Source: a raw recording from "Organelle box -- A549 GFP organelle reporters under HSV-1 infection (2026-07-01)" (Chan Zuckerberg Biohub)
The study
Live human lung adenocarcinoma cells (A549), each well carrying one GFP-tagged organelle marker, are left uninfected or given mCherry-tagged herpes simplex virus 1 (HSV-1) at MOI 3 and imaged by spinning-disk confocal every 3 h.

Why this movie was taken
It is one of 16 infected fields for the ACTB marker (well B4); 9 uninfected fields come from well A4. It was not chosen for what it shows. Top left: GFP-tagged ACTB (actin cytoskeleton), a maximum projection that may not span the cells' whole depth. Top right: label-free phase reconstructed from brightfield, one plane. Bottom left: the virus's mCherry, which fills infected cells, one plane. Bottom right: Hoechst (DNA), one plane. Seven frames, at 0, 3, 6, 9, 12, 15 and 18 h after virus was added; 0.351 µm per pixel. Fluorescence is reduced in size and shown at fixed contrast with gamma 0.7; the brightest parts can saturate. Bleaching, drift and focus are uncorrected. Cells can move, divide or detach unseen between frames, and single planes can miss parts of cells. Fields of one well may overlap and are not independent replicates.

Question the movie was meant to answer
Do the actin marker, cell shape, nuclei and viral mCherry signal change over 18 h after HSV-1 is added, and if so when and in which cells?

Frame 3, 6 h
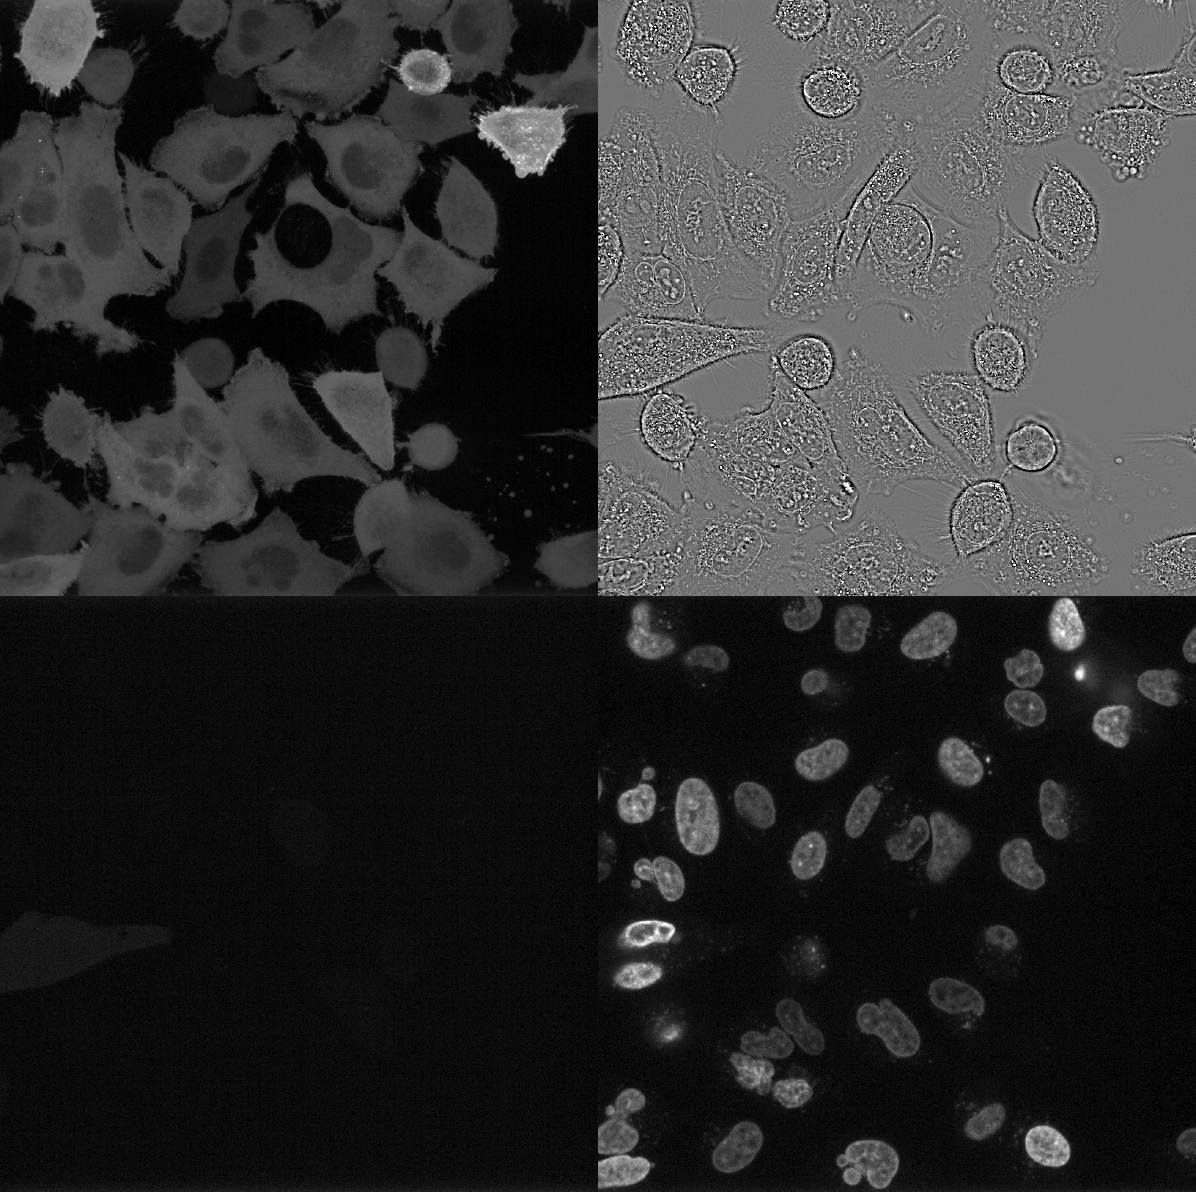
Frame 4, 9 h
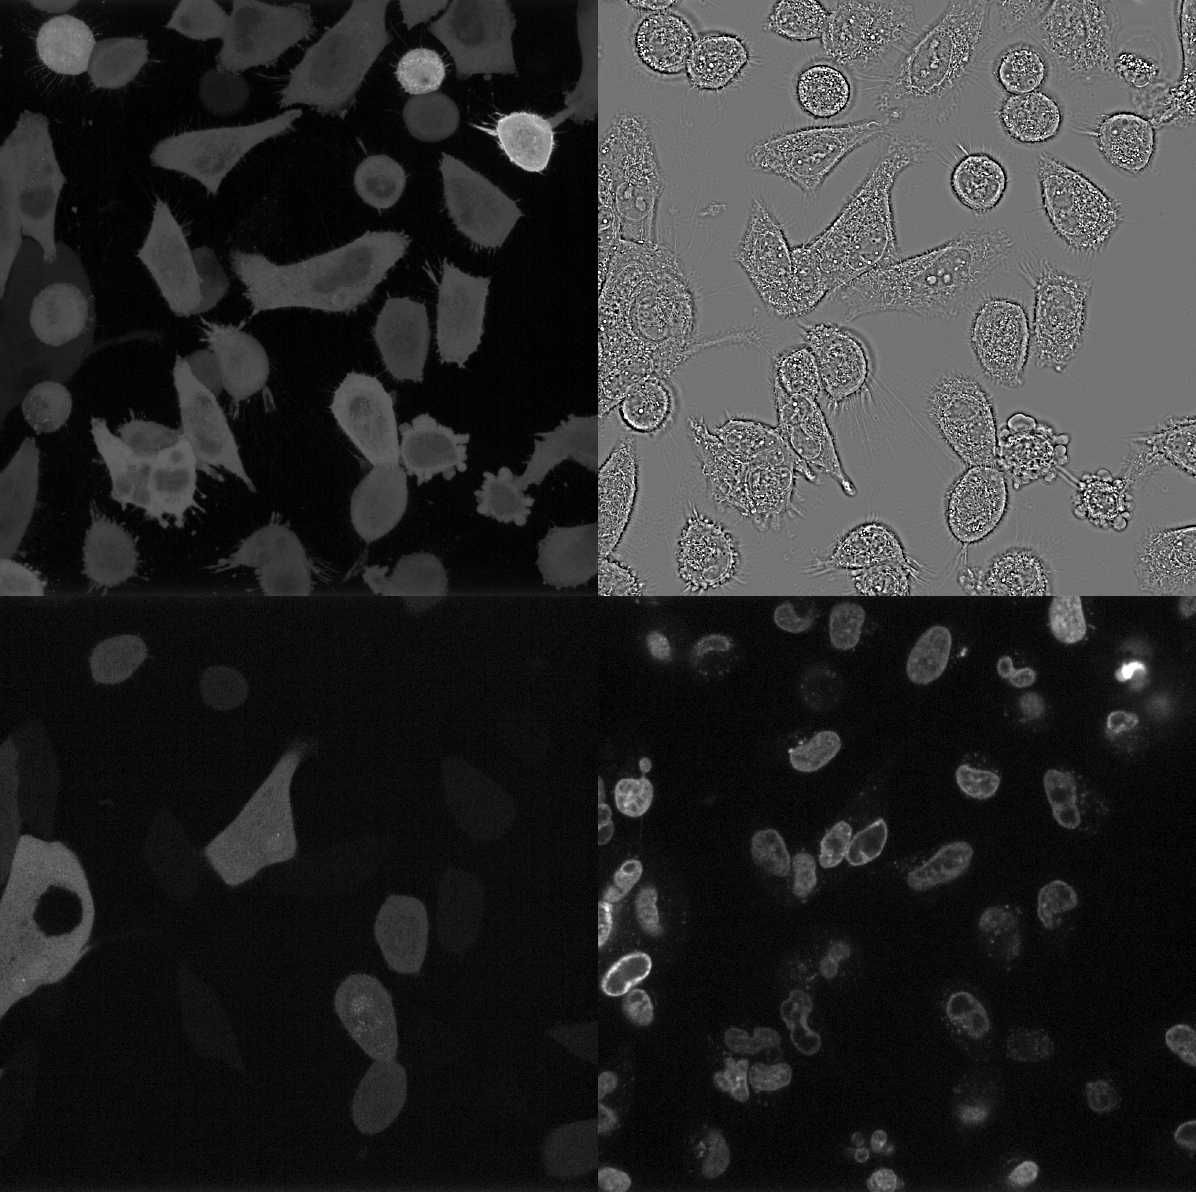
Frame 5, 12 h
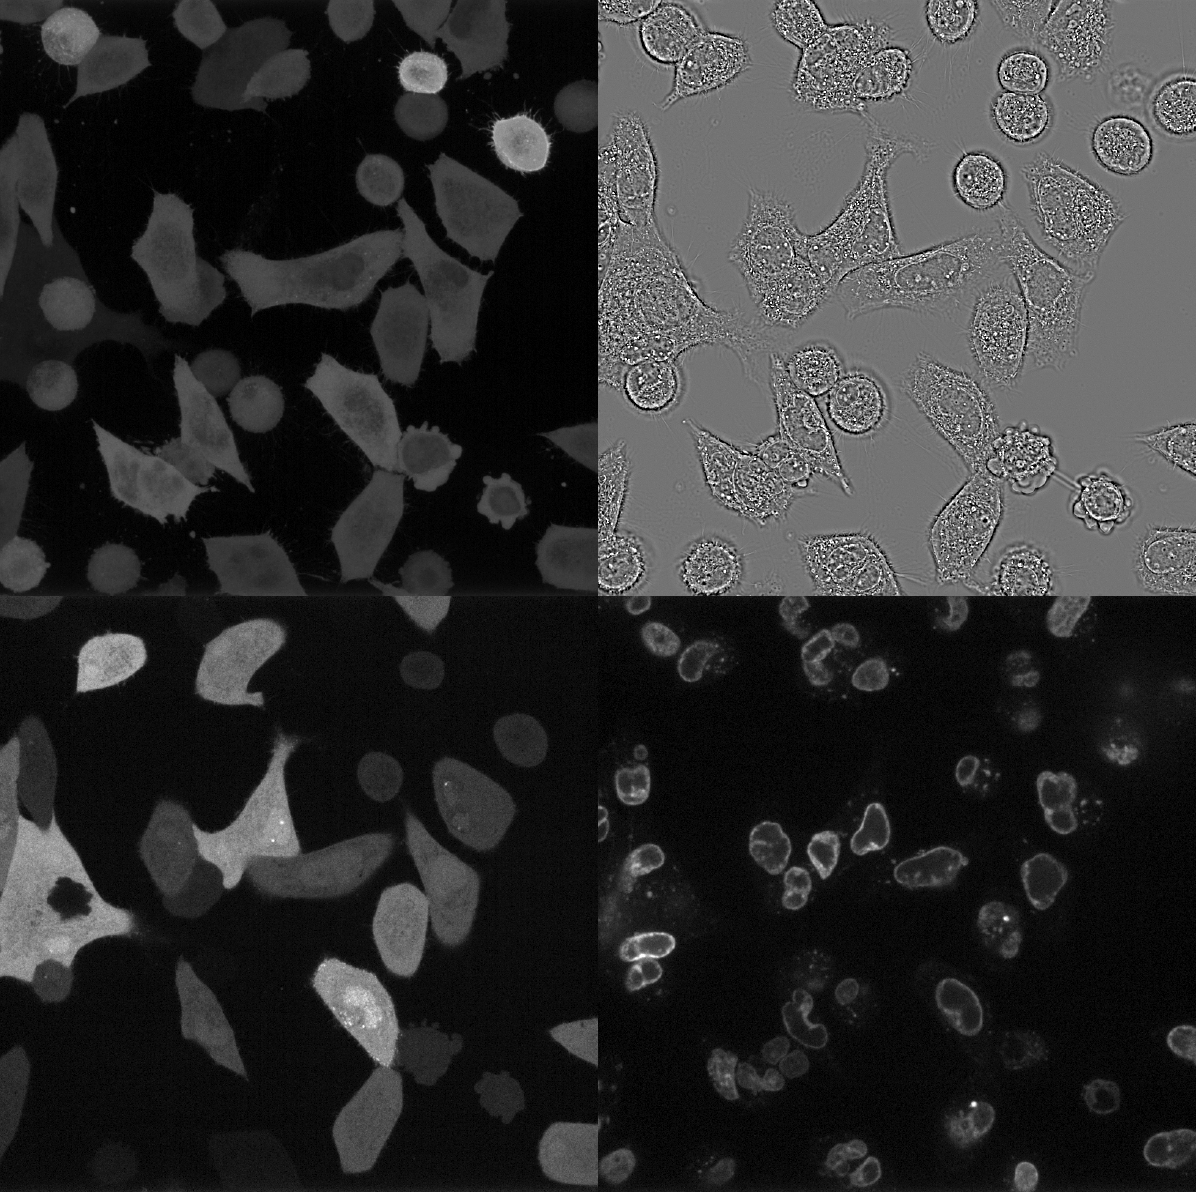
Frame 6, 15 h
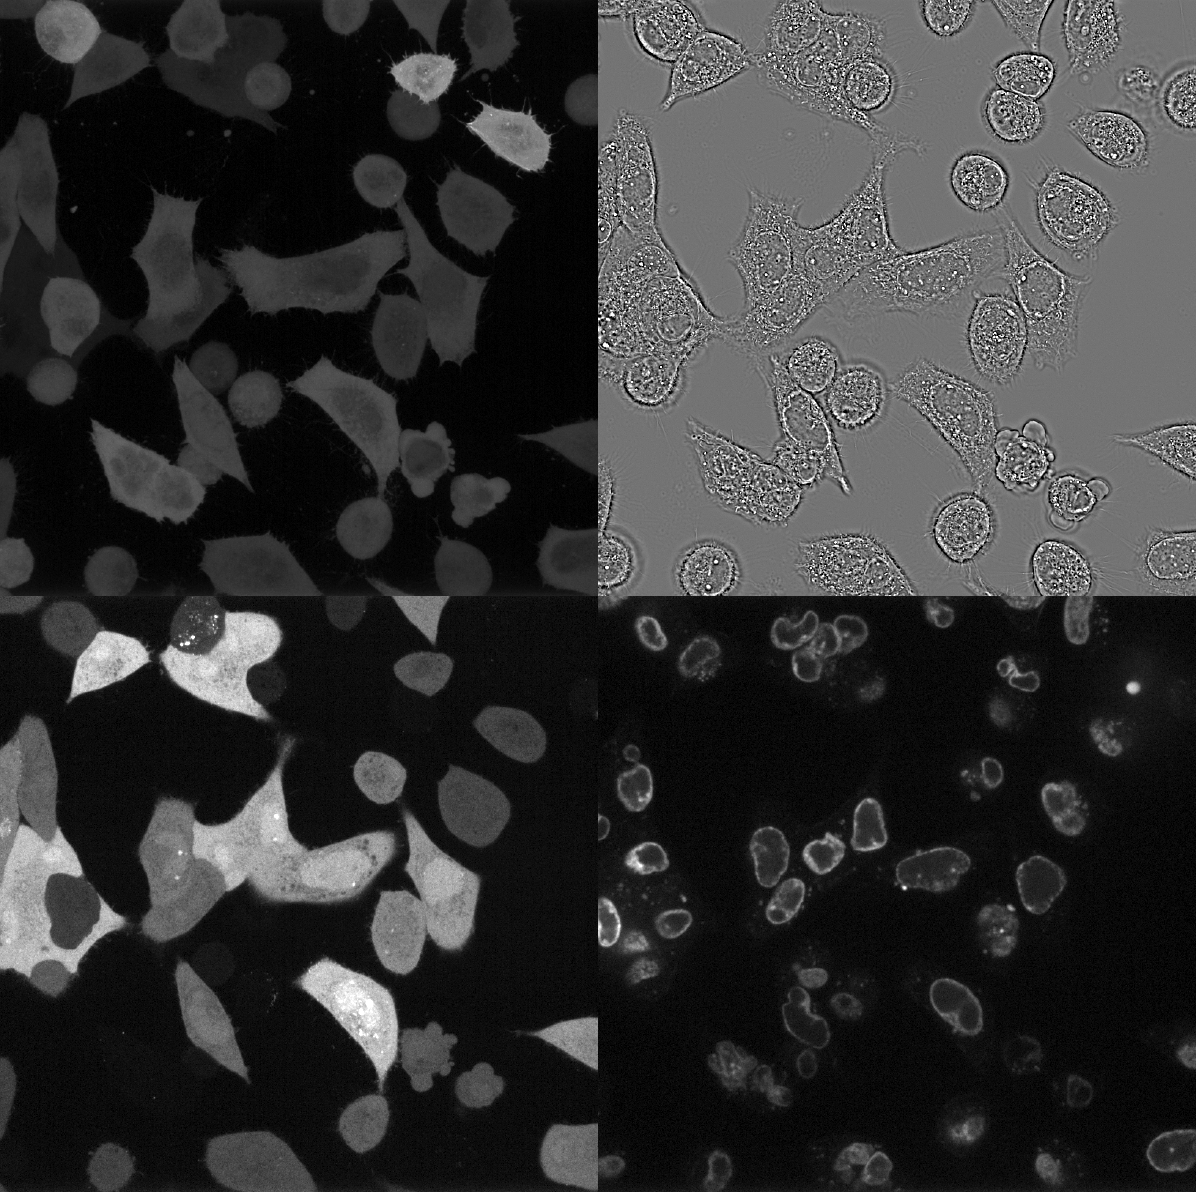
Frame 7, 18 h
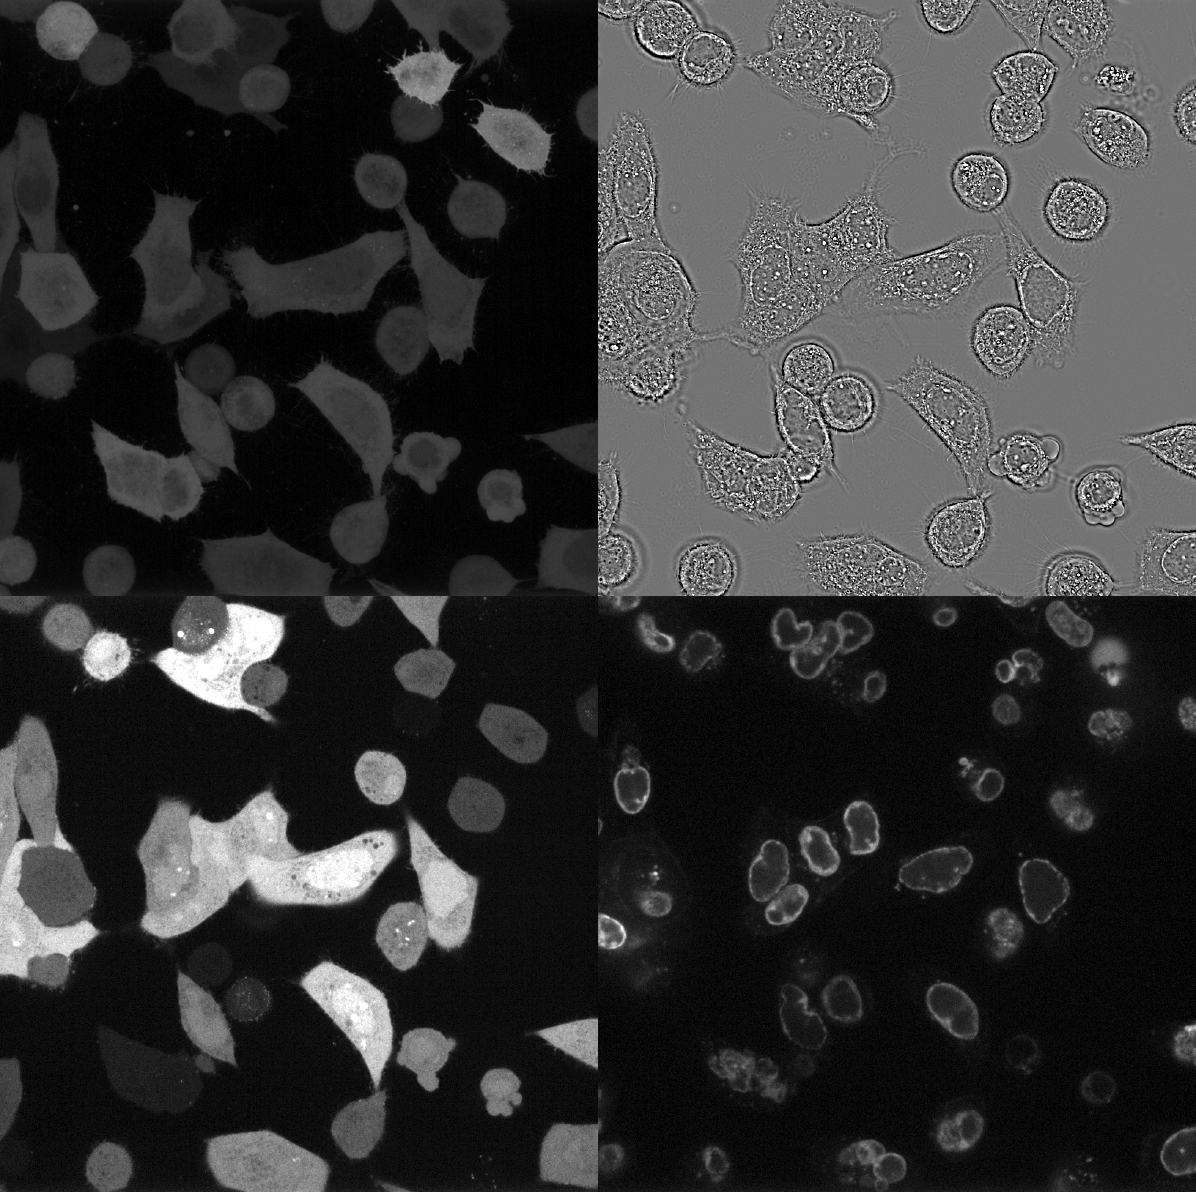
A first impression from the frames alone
Bright mCherry puncta in a dim round cell embraced by a very bright cell, becoming fewer and larger. Seen: at 15 h this dim round cell holds several small puncta far brighter than its own diffuse mCherry. At 18 h it holds fewer, larger ones. The neighbour wrapped around it is one of the brightest cells in the field. Known: mCherry resists acid and proteases, so it can persist in lysosomes. Inference: the dim cell may be taking up fragments, vesicles or blebs from its bright neighbour and merging them in endolysosomes. Autophagy of its own mCherry or reporter aggregation are alternatives. If the mCherry is transferred, some of the late 'positive' signal would not be the cell's own expression.

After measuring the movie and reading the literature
Bright viral-reporter specks mostly sit inside the nucleus
In one herpes-infected cell the bright red specks that become fewer and larger lie almost all within that cell's own nucleus in the imaged plane, and similar specks arise in cells with no brighter neighbour, so they look like clumps of virus-made red protein rather than material taken from the cell next door.

What could not be tested comes first: mCherry was saved as one plane, so depth is unknown; the tagged gene is not named; there is no lysosome or capsid marker; and at 3 h spacing no merging was watched.

The observation is correct for the one cell described. A dim round cell against a very bright one shows many specks at 15 h and mainly two large round bodies at 18 h. Thresholded objects fall from 8 to 5, although two of the 15 h objects are chains with more total area than either later body, and saturation makes the summed excess (20,638, then 18,385) a lower bound. The cell was nearly dark at 12 h and its diffuse signal then rose, as expected of its own late viral expression.

The uptake explanation is not supported. Infection pushes chromatin into a bright Hoechst rim. Tested against that rim, 8 of 9 bright objects at 15 h and 6 of 8 at 18 h, including both large bodies, are inside the nucleus; control points in nucleus and cytoplasm separate cleanly. The exceptions include one edge object per frame beside the bright cell, for which transfer is not excluded. A second dim cell held by the same neighbour has no specks. In field_B_4_13 grains at 6 h give way to four nuclear bodies by 9-12 h, and in field_B_4_8 two nuclear bodies exist at 6 h, with no cell in either field more than twice as bright to act as donor.

The result must not be stretched to all specks. Saturated spots in four infected fields are nuclear in 7/7 at 9 h, 30/38 at 12 h, 38/69 at 15 h and 38/58 at 18 h, against 2.0, 10.2, 16.9 and 14.9 by area, but they share cells and one well, and many late ones are cytoplasmic. A looser detector shows no nuclear enrichment in the main field. In one detached cell of field_B_4_8, growing clusters lie beside the visible nucleus: no neighbour is needed there, but neither is the nucleus. The single uninfected field opened had no specks at 9-18 h.

The best reading is virus-made mCherry clumping in the cell's own nucleus. Fluorescent VP26 HSV-1 is known to make small nuclear flecks and large nuclear aggregates (PMC3432071). What is new is only the setting. The practical point for this archive is that mCherry is not purely a diffuse cell-fill, and such specks should not be read as transfer. A z-stack with VP5 and LAMP1 staining, and the virus genotype, would decide the rest.

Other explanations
1. Uptake from the bright neighbour into endolysosomes: about 5% for the large focal bodies. For: contact; 1 edge object per frame at the interface and small interface grains. Against: nuclear position, same change in cells without a brighter donor (3 examined), 1 of 1 other embraced dim cell negative. Not excluded for the edge grains.
2. The cell's own autophagy/lysosomes: about 7% for the focal bodies; open, perhaps likely, for juxtanuclear clusters in other cells. No marker to test it.
3. Cytoplasmic or surface virus particles: plausible for border and edge grains, not for 2.6-3 µm bodies.
4. Puncta of the neighbour overlapping in depth, or a cytoplasmic body indenting the nucleus: about 3%; no mCherry z-stack to test it.
5. Noise, bleed-through, debris: rejected for the large bodies. Multi-pixel, in two frames, none at 9-18 h in the control, no matching Hoechst spot.
6. Processing: mCherry is a single slice, neither projected nor averaged, so projection cannot make these. Downsizing and gamma cannot create sharp nuclear bodies, but saturation blunts sizes and 3 h sampling could make appearance and loss of different bodies look like merging.

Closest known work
PMC3432071 (opened), the nearest: fluorescent VP26 HSV-1 forms small nuclear flecks and large nuclear aggregates plus cytoplasmic capsids, depending on tag, cell type and time; it cites an RFP-tagged strain that aggregates late. Same: nuclear bodies, small grains, cytoplasmic particles. Different: known tag, Vero/HeLa/RPE/neurons, mainly fixed cells. Left as new: only the setting (A549, unnamed mCherry virus) and a 3-hourly view of grains giving way to larger bodies.
PMC5977239 (opened): VP26-mNeonGreen HSV-2, nuclear, cytoplasmic and membrane signal; calls nuclear aggregates a persistent problem of earlier tags; its own virus has none.
PMC12716837 (opened): eYFP-VP26 HSV-1 puncta in nucleus, cytoplasm and between U2OS cells at 16 h; cryo-imaging, no coarsening.
PMC12262588 (opened): HSV-1 fluidises the nucleus so replication compartments and synthetic condensates coalesce; different bodies.
PMC8123221 (not opened, abstract only): ICP4 nuclear condensates.

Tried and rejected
- Tests the nuclear claim needs: position against the Hoechst rim with controls (run, passed for the focal cell); GFP/mCherry alignment (run, zero shift); depth by z-stack and identity by staining (cannot be run).
- Looser detector with eroded mask: not enriched in the main field, inconsistent elsewhere.
- Dim/bright split of nuclei: no consistent difference.
- Isolation: the field_B_4_13 cell is next to a GFP-positive neighbour, so it is described as 'no brighter donor', not as isolated. I withdraw my earlier wording. The automatic footprint joins touching cells, so isolation of (160,120) rests on the 15 h footprint (592 µm2) and the images.
- A check missed the two 18 h focal bodies (its background filter swallowed them); redone in checks. A check failed on a script error.
- Search for reporter transfer between infected cells: no match.

